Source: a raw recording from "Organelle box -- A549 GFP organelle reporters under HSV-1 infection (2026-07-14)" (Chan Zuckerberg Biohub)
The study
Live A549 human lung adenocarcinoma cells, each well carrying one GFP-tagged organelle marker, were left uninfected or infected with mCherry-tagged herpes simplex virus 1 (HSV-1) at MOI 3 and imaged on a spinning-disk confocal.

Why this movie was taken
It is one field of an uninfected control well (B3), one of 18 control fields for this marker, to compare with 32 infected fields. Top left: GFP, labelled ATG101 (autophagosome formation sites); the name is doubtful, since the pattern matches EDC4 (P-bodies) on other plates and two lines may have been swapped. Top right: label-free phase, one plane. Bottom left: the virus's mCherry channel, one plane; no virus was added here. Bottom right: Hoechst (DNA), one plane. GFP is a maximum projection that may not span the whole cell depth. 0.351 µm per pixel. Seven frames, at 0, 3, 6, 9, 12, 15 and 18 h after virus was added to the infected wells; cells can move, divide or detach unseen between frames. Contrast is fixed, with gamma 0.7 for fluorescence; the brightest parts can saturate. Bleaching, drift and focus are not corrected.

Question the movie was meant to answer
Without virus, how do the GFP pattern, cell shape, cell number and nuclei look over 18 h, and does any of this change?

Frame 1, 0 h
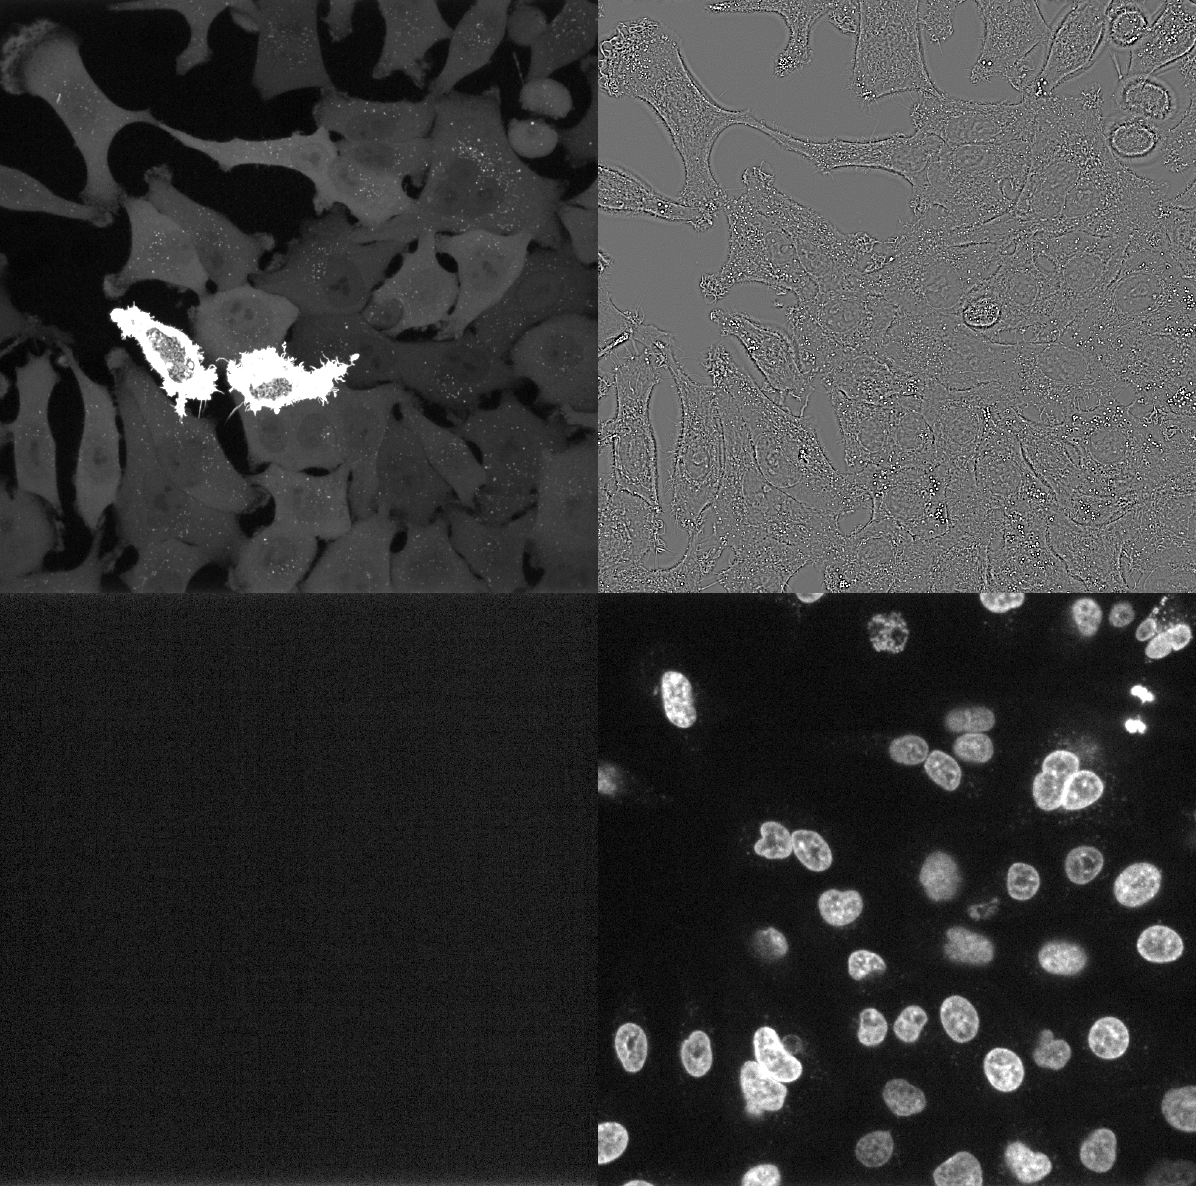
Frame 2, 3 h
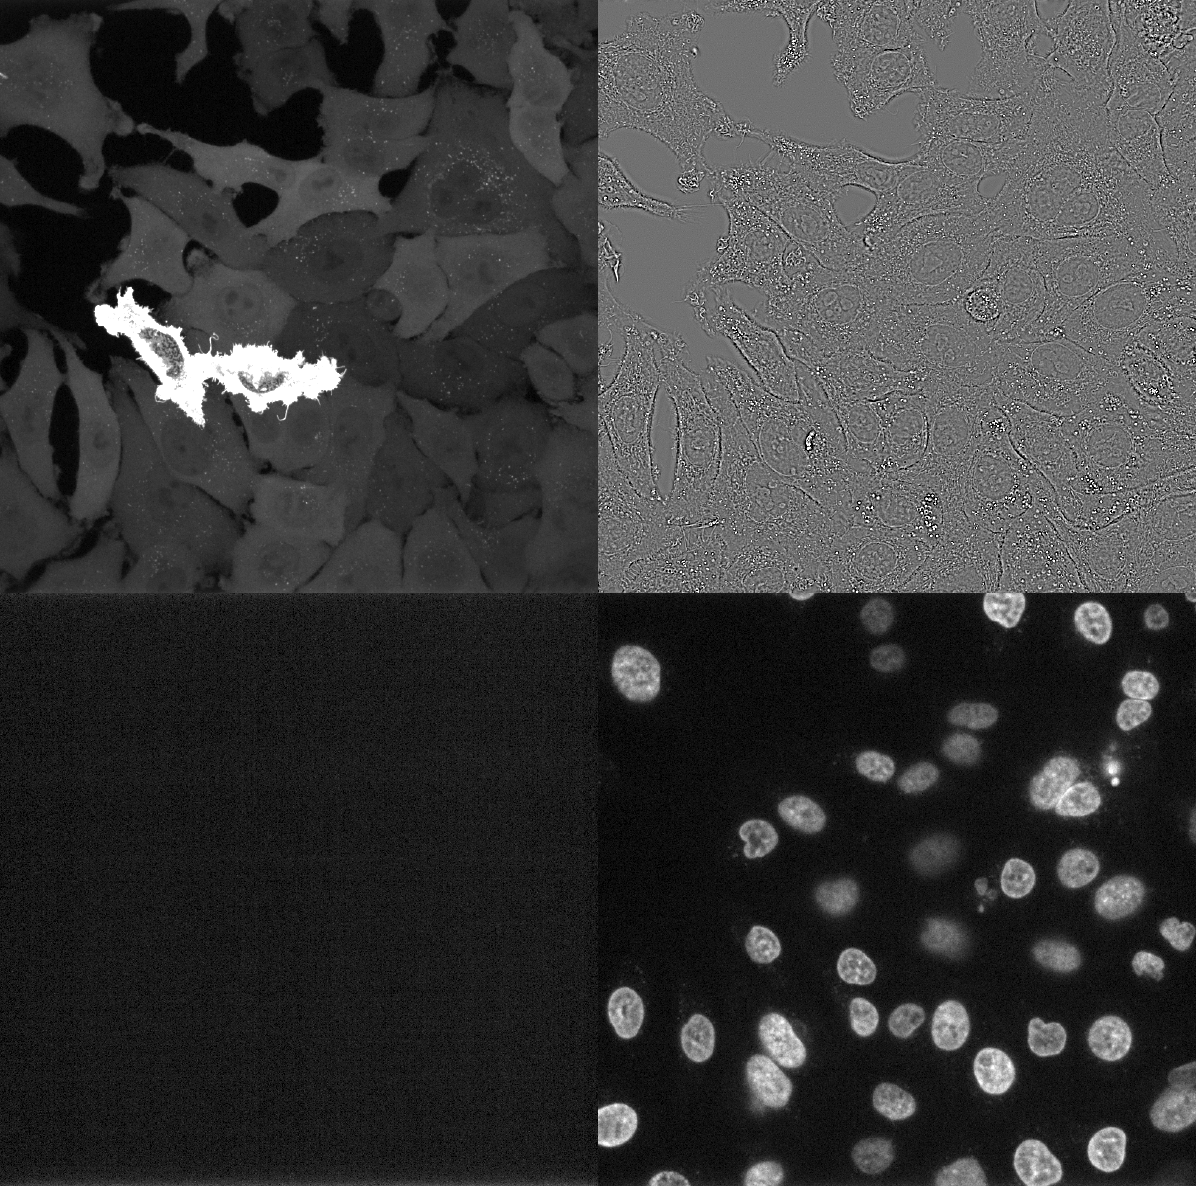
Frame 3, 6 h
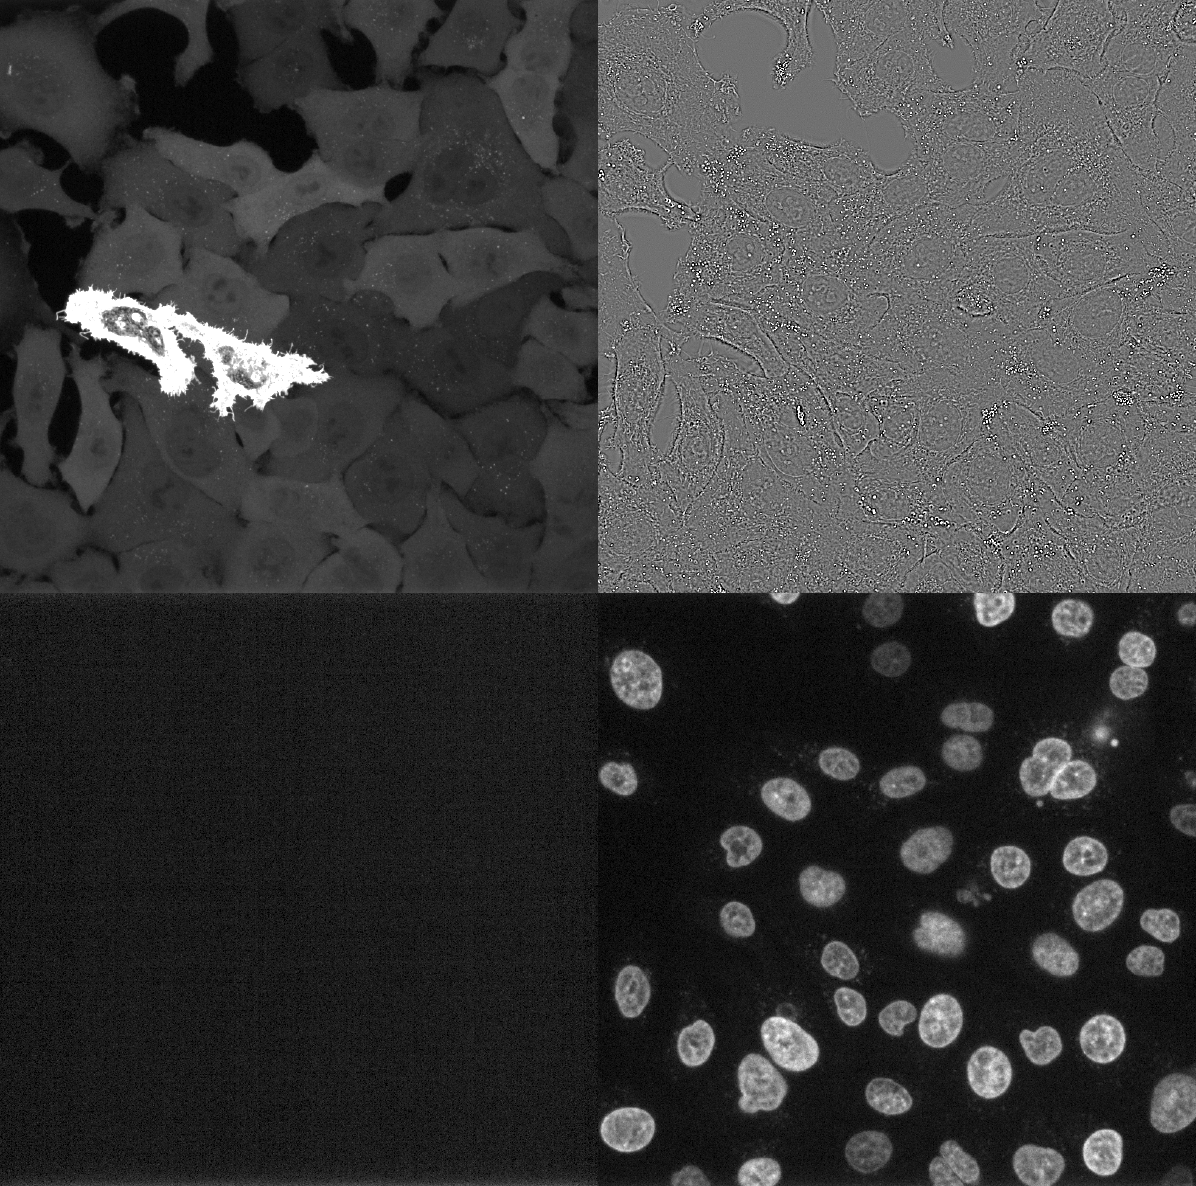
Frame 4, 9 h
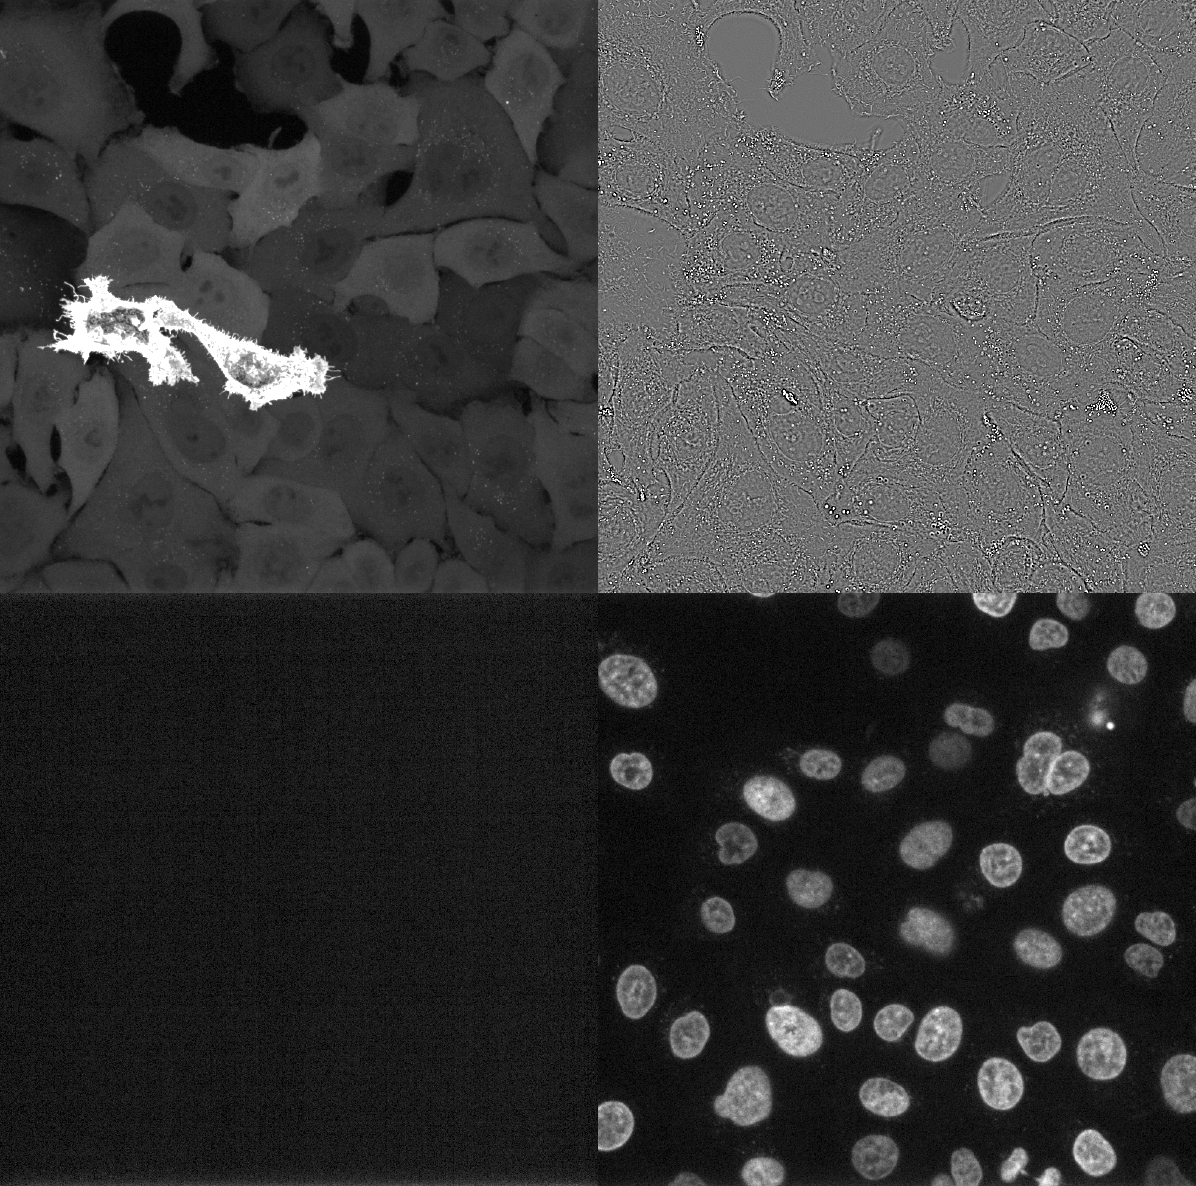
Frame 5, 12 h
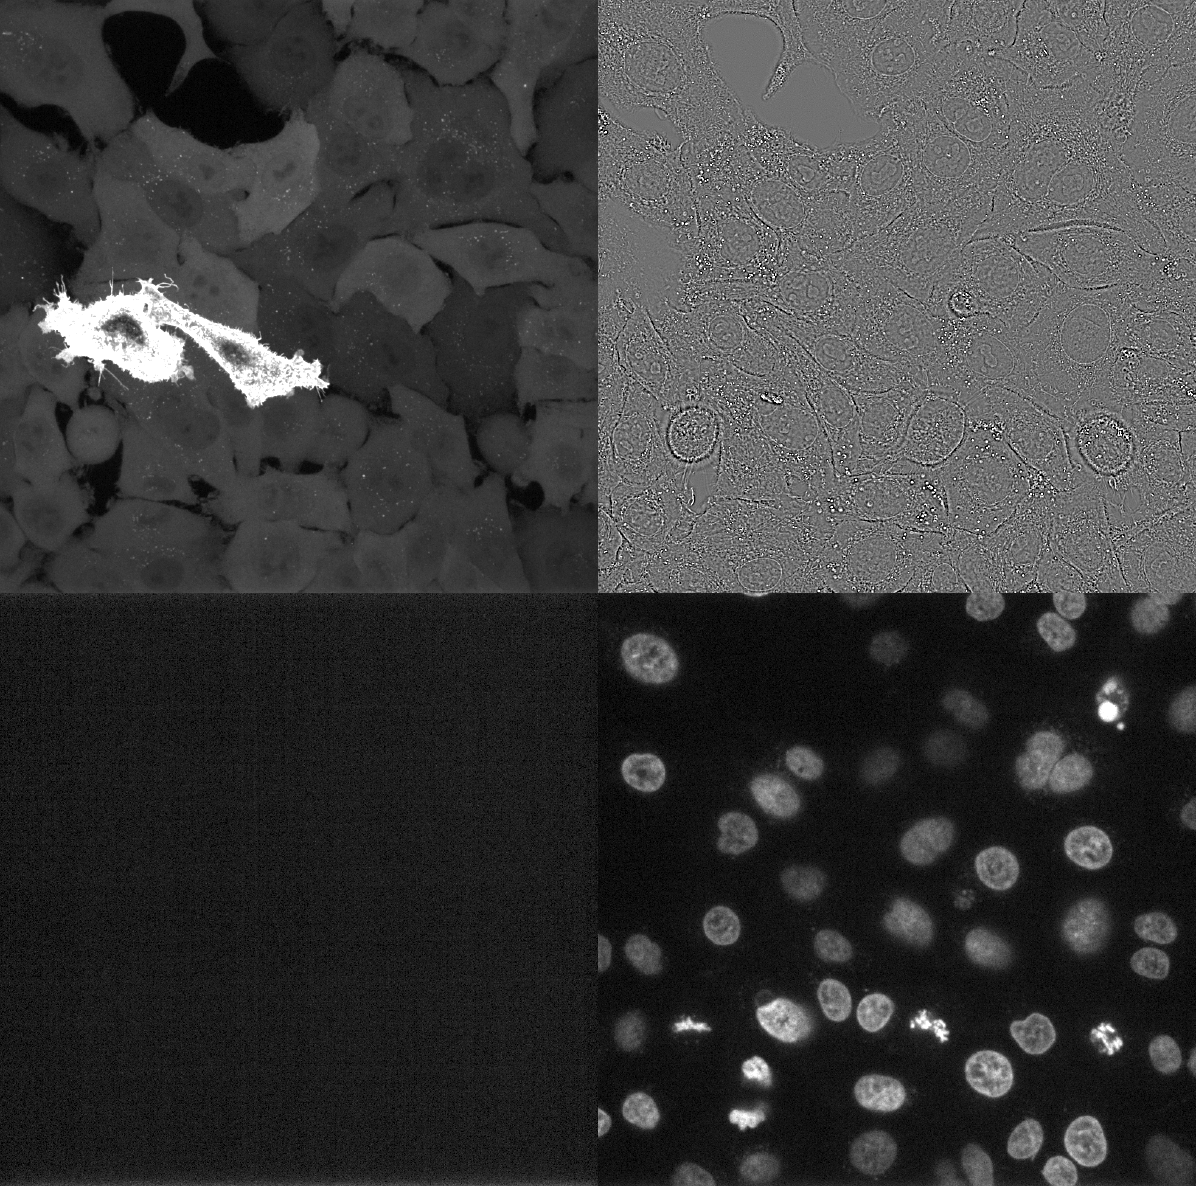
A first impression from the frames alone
Marker puncta are largely lost over 18 h without virus, while the diffuse pool holds steady. Seen: by the notes' counts, puncta fall from about 29 to 4 per 1000 µm² of cell area, mostly in the first 6 h, while diffuse cytoplasmic signal is nearly unchanged. Two other control fields also lose puncta. Known: P-bodies respond to nutrients and growth state, and ULK1-complex puncta respond to starvation. Inference: handling, medium change or a pre-imaging stress may have induced the foci at 0 h, which then dissolve on recovery; crowding is another possibility. Overall bleaching or loss of expression should also dim the diffuse pool, so neither explains the change well alone. The shift could be mistaken for a viral effect.

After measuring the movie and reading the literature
Glowing specks fade early in uninfected cells
In uninfected lung cancer cells, 76 of 82 cells that could be followed over the first three hours had fewer small glowing specks of a tagged protein at the end of that time, while the even background glow in the main film stayed nearly steady; why the specks fade was not tested.

What is untested comes first. The cause of this loss cannot be established here: there is no frame before 0 h, no undisturbed well, no late-first-illuminated field, no full stack and no settled marker identity. The record describes no handling.

What is seen: uninfected A549 cells begin with many small GFP foci and lose most of them early. In the main field foci fall from 29.2 to 8.3 per 1000 µm² by 6 h and 5.7 by 18 h; raw number falls from 747 to 202, so growing cell area is not the reason. The late values are near the noise floor of 4 to 7. Following nuclei from 0 to 3 h, focus density was lower in 76 of 82 control cells over four fields in two wells, and at least halved in 47 of 82. Diffuse signal in the main field went only 331 to 322. Foci held 0.85% of the GFP, so their release would not visibly brighten the cytoplasm.

The size of the effect varies. Both A3 fields fall steeply by 3 h; B3_8, in the same well as the main movie, falls slowly, and its total at the relative threshold did not change by 3 h (544, 546). Three fields partly rebound at 12 h, and A3_6 regains nearly its whole-field number, though not its density. Infected fields drop too (21 of 25 linked cells), so an early fall in infected wells should not be credited to virus without controls. HSV-1 ICP27 is described as inhibiting P-bodies, which makes that misreading easy.

Could the projection have made it? Blur alone could mimic the count. Against that, main-field spots stay sharp (0.43 to 0.42), and the blur needed for the A3_6 fall would leave 34 coarse bodies in a cell that showed 62. But spots widen slightly in the other three controls, A3 diffuse signal dips, and an unsampled slice of depth would escape these tests. Focus may exaggerate the fall there.

Crowding is a poor account of the early loss in A3_2, which was still sparse, but equal-area comparisons are mixed, so it may contribute. Light exposure is not excluded.

The preferred reading, at about even odds, is a foci-rich starting state raised by handling. Known work shows that EDC4 foci number varies with cell state, though arsenite did not raise it in macrophages. What remains new is only the baseline drift in these wells. Its use is as a caution for the infected comparison, not as new biology.

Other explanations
1. Crowding, spreading or flattening, about 18%. For: area rises in all controls; at 0 h foci are denser beside gaps (B3_0 55 vs 28, small bin; A3_6 41 vs 23; A3_2 47 vs 34; B3_8 46 vs 31). Comparisons at equal area are mixed: B3_0 at 0 h (25.5 thousand µm²) 29.2 vs A3_2 at 12 h (25.3) 11.3 speaks against; B3_8 at 12 h (29.2) 17.3 vs B3_0 at 3 h (29.5) 14.9 does not. Cell thickness was not measurable. 
2. Focus or incomplete projection depth, about 12% as the main cause. For: uniform blur of 1 to 1.5 px mimics the count; spots widen slightly in the other controls (A3_6 0.40 to 0.45, A3_2 0.41 to 0.47, B3_8 0.41 to 0.50); A3 edges soften and diffuse dips at 3 to 6 h. Against: main-field sharpness and the coarse-cell blur test. A missing slice of depth, rather than blur, could leave in-plane spots sharp and was not testable without stacks. 
3. Light exposure, about 12%. For: no late-first-exposed field. Against, weakly: diffuse GFP ends near or above its start in four control fields. The infected fields are no evidence, since raw numbers do not recover. 
4. Nutrient, growth-state or cell-cycle change of the culture, about 8%, untested. 
5. Virus in this well: mCherry flat at about 24 to 26; very unlikely. 
Marker identity (EDC4 or ATG101) is unresolved, and 3 h spacing cannot tell dissolving bodies from turnover.

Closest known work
Nearest opened: PMC4430274: counts EDC4 and Dcp1a foci in fixed THP-1 macrophages; number varies with polarisation and LPS, but arsenite did not raise it. Same: number of EDC4 foci depends on cell state. Differs: fixed cells, different line, no untreated time course of loss; it also speaks against a general 'stress makes P-bodies' reading. Left as new: only the description of this early baseline drift in live A549 control wells. 
PMC13615683 (opened): DYRK1B activity maintains P-body number in cancer cells. Differs: genetic or drug cause. 
PMC8143212 (opened): GFP-ATG13 puncta appear and disperse under starvation; relevant only if the marker is ATG101. Differs: single events under starvation. 
PMC8767106 (opened): says HSV-1 ICP27 shares inhibition of P-bodies and stress granules; no uninfected drift in the passage read. 
PMC9987799 (opened): EDC4 in P-body assembly; no such time course in passages read. 
PMC4284759 (abstract only): EDC4 and mTORC1. 
PMC6296482, PMC10679417, PMC2171635 could not be opened.

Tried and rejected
Dilution by growing area: rejected in the main field (747 to 202), not for the late part of A3_6 (453 at 18 h). 
Nuclear GFP texture as a focus measure: dropped, dominated by foci and outliers. Hoechst texture is constant in the main field (0.126, 0.127) but from another channel and plane. 
First tracking of the A3_6 dim cell used a shrinking mask and falsely showed loss; replaced by a fixed circle. 
The '15' printed in a check is patch size; real spot numbers are in a check. 
In a check the printed zeros for coarse-cell n300 and excess are invalid (apparently measured on an array zeroed outside another mask; inferred); only its n100 counts are used. The printed heading says drift-corrected, but no drift correction was applied to the linking. 
First report's argument that infected cells 'regain foci' against bleaching is withdrawn. Its excuse that the B3_8 left cell fell only because it divided is withdrawn, since it fell earlier. 
A check failed on panel size.

